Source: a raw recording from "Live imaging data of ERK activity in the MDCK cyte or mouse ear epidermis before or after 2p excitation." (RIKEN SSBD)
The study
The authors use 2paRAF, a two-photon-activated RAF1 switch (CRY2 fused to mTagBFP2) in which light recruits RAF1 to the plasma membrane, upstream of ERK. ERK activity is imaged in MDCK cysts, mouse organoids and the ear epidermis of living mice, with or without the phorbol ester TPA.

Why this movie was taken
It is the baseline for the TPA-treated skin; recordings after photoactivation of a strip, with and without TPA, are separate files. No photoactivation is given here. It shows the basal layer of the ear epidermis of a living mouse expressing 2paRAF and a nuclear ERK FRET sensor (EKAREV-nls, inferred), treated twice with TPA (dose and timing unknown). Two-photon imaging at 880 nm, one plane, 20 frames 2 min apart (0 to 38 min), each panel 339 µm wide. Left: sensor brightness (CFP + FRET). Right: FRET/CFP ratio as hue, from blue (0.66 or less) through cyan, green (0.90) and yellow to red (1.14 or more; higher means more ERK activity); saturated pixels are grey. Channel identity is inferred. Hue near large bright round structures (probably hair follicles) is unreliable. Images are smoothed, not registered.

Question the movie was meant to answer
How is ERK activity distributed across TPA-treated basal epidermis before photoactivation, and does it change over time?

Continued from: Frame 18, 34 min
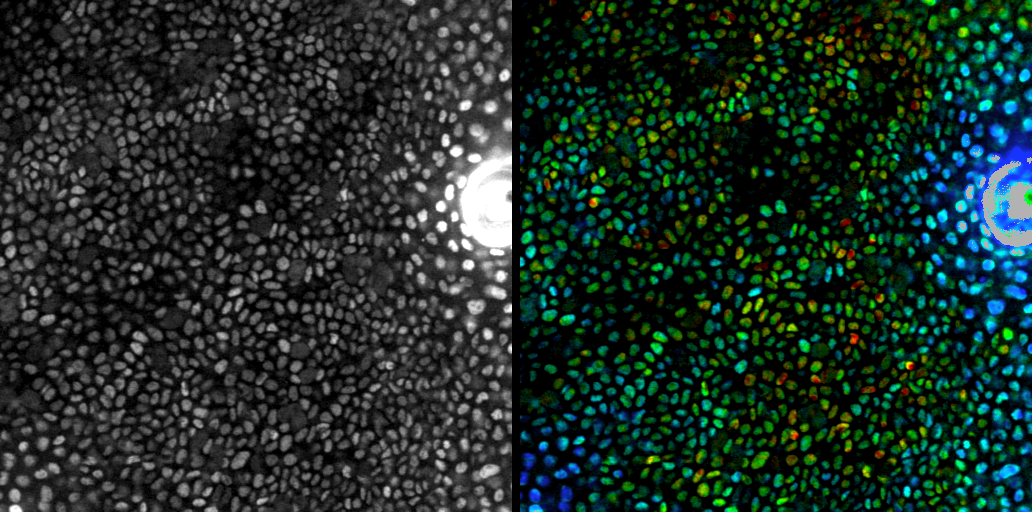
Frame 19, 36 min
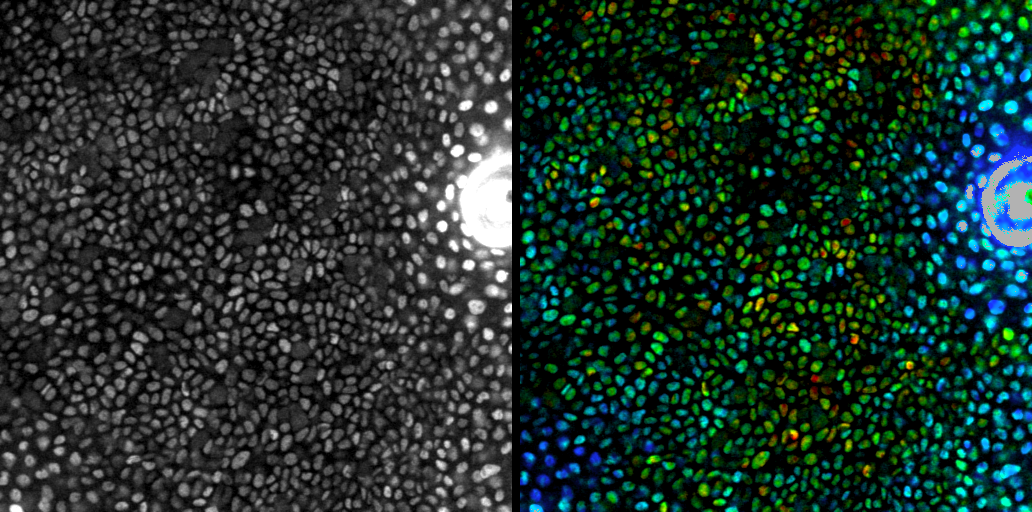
Several local ERK patches are now active at once. In the follicle-distant half, about a quarter of the cells within 40 µm read raised, up from 6% at 30 min, and three or four neighbours climb together. In the lower field, a cluster around the long-lived high cells reaches its strongest reading, with a mean near 1.0 in its core. The burst near the upper edge remains high at its centre. Moderate cells interleave with raised ones in each patch, so relay and partly independent pulses remain possible, but chance alone is a weak explanation for so many neighbours.

Between mid-field and the follicle, activity recedes: the row's follicle-side nucleus, the most active at 34 min, falls to a moderately raised ratio, and most small high nuclei below it slip, while the very high nucleus just above stays high. Phosphatases probably limit these pulses.

The rounded cell beside the row now resolves into two parts about 20 min after its nucleus dispersed, so it is dividing. Low readings among the rounder far-corner nuclei increase as the sheet brightens, again fitting a slight depth change.

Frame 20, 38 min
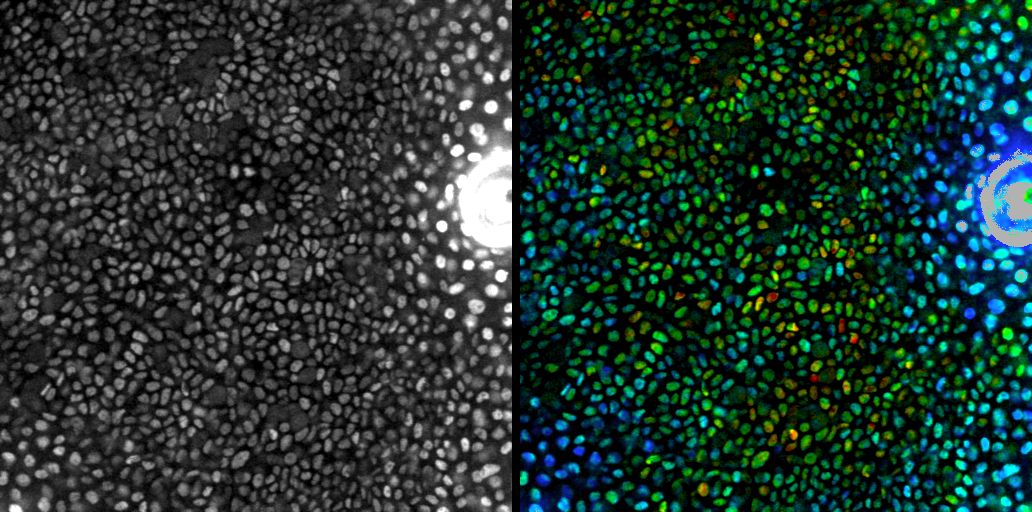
The ERK burst near the upper edge collapses as the recording ends. The mean in its core falls from 1.03 to 0.96 within 2 min, and several high nuclei there fall back together, about 14 min after the group first rose. The follicle-distant patch also recedes, and the lower-field cluster weakens. Phosphatases and receptor feedback probably shut these cells off. The nucleus just above the row between mid-field and follicle falls from very high to raised; the row stays raised and gains a nucleus on its follicle side. Toward mid-field one nucleus climbs to very high, and the long-lived high cell in the lower field persists.

The rounded cell beside the row now shows two separate nuclear areas where one nucleus stood before 16 min, so a basal cell has gone from envelope breakdown to daughter nuclei in about 20 min.

Over 38 min, sustained single-cell activity, brief pulses and local groups coexist, and the sheet's average ratio has drifted slightly upward since the start. This movie alone cannot assign that to TPA. More saturated nuclei near the follicle fit glare or a focal shift, not ERK loss.

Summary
Basal keratinocytes renew the epidermis, and RAF-MEK-ERK signalling, opposed by phosphatases, helps set their proliferation. In other work, a second TPA dose raises the frequency of both radial ERK bursts and cell divisions through EGF receptors and their ligands (PMC4337632). Here most nuclei held intermediate ERK ratios from 0 to 38 min, with scattered high cells among moderate neighbours. One lower-field cell stayed high throughout, while an elongated nucleus in the follicle-distant half began high and declined. Others pulsed: a small follicle-distant nucleus was high at 6-12 min, dipped at 14 min and rose again at 20-22 min.

From 24 min a group near the upper edge rose together, peaked at 30 min and fell by 38 min. Its effect was strongest within about 20 µm and reached roughly 30 µm, with outer cells tending to rise later. Weaker patches followed in the follicle-distant half (32-36 min) and the lower field (34-38 min). Meanwhile the sheet was dividing: nuclei repeatedly dispersed into large diffuse cells, and several of these became two daughter nuclei. Ratios stayed low beside the follicle and in the far corner, where glare or suprabasal depth probably contributes.

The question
The movie answers this largely. Before photoactivation, ERK activity is a cell-by-cell mosaic (0 min) with higher ratios toward the upper edge. It changes on three scales: single-cell pulses (16-24 min), a local burst (24-38 min, near the upper edge), and a slow rise of the whole sheet. At matched focus the mean ratio goes from 0.83 at 2 min to 0.86 at 38 min, about 70% of tracked cells rise, and the share of raised cells roughly doubles from about 3% to 6%.

Two limits remain. Focus swings every 8 to 10 min and ratios read higher when the plane is dim, so frame-to-frame shifts of the sheet are unreliable. And although the upper-edge group resembles a published radial burst, its outward speed could not be measured here, because single-cell peak times did not order with distance.

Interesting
1. Many basal cells are in mitosis: roughly twenty diffuse cells at a time among about 950 nuclei. One went from envelope breakdown at 16 min to two daughter areas at 36-38 min. Untreated skin in a companion movie, from a separate recording, has far fewer such bodies, consistent with TPA driving division. I am confident of the divisions, less sure of the exact count. A histone marker and a cell-cycle reporter would fix the rate and show whether ERK bursts precede mitosis.

2. The upper-edge group behaves like a spontaneous ERK burst in primed tissue. In other work these last about 30 min and reach about 50 µm (PMC4337632); this one is shorter and smaller. I am confident that neighbours rose together, moderately so that activity spread outward. Faster imaging, with an EGF receptor or metalloprotease inhibitor, would test ligand relay.

3. The slow rise has no assigned cause. TPA signalling may still be developing, slow depth drift may contribute, 880 nm light might weakly activate 2paRAF, or CFP might bleach faster than FRET. Summed brightness does not fall at matched focus, and untreated 2paRAF skin imaged the same way shows no steady rise away from its photoactivated strip, which weakens the last two. Vary laser dose and compare mice lacking 2paRAF or carrying a phosphorylation-dead sensor.

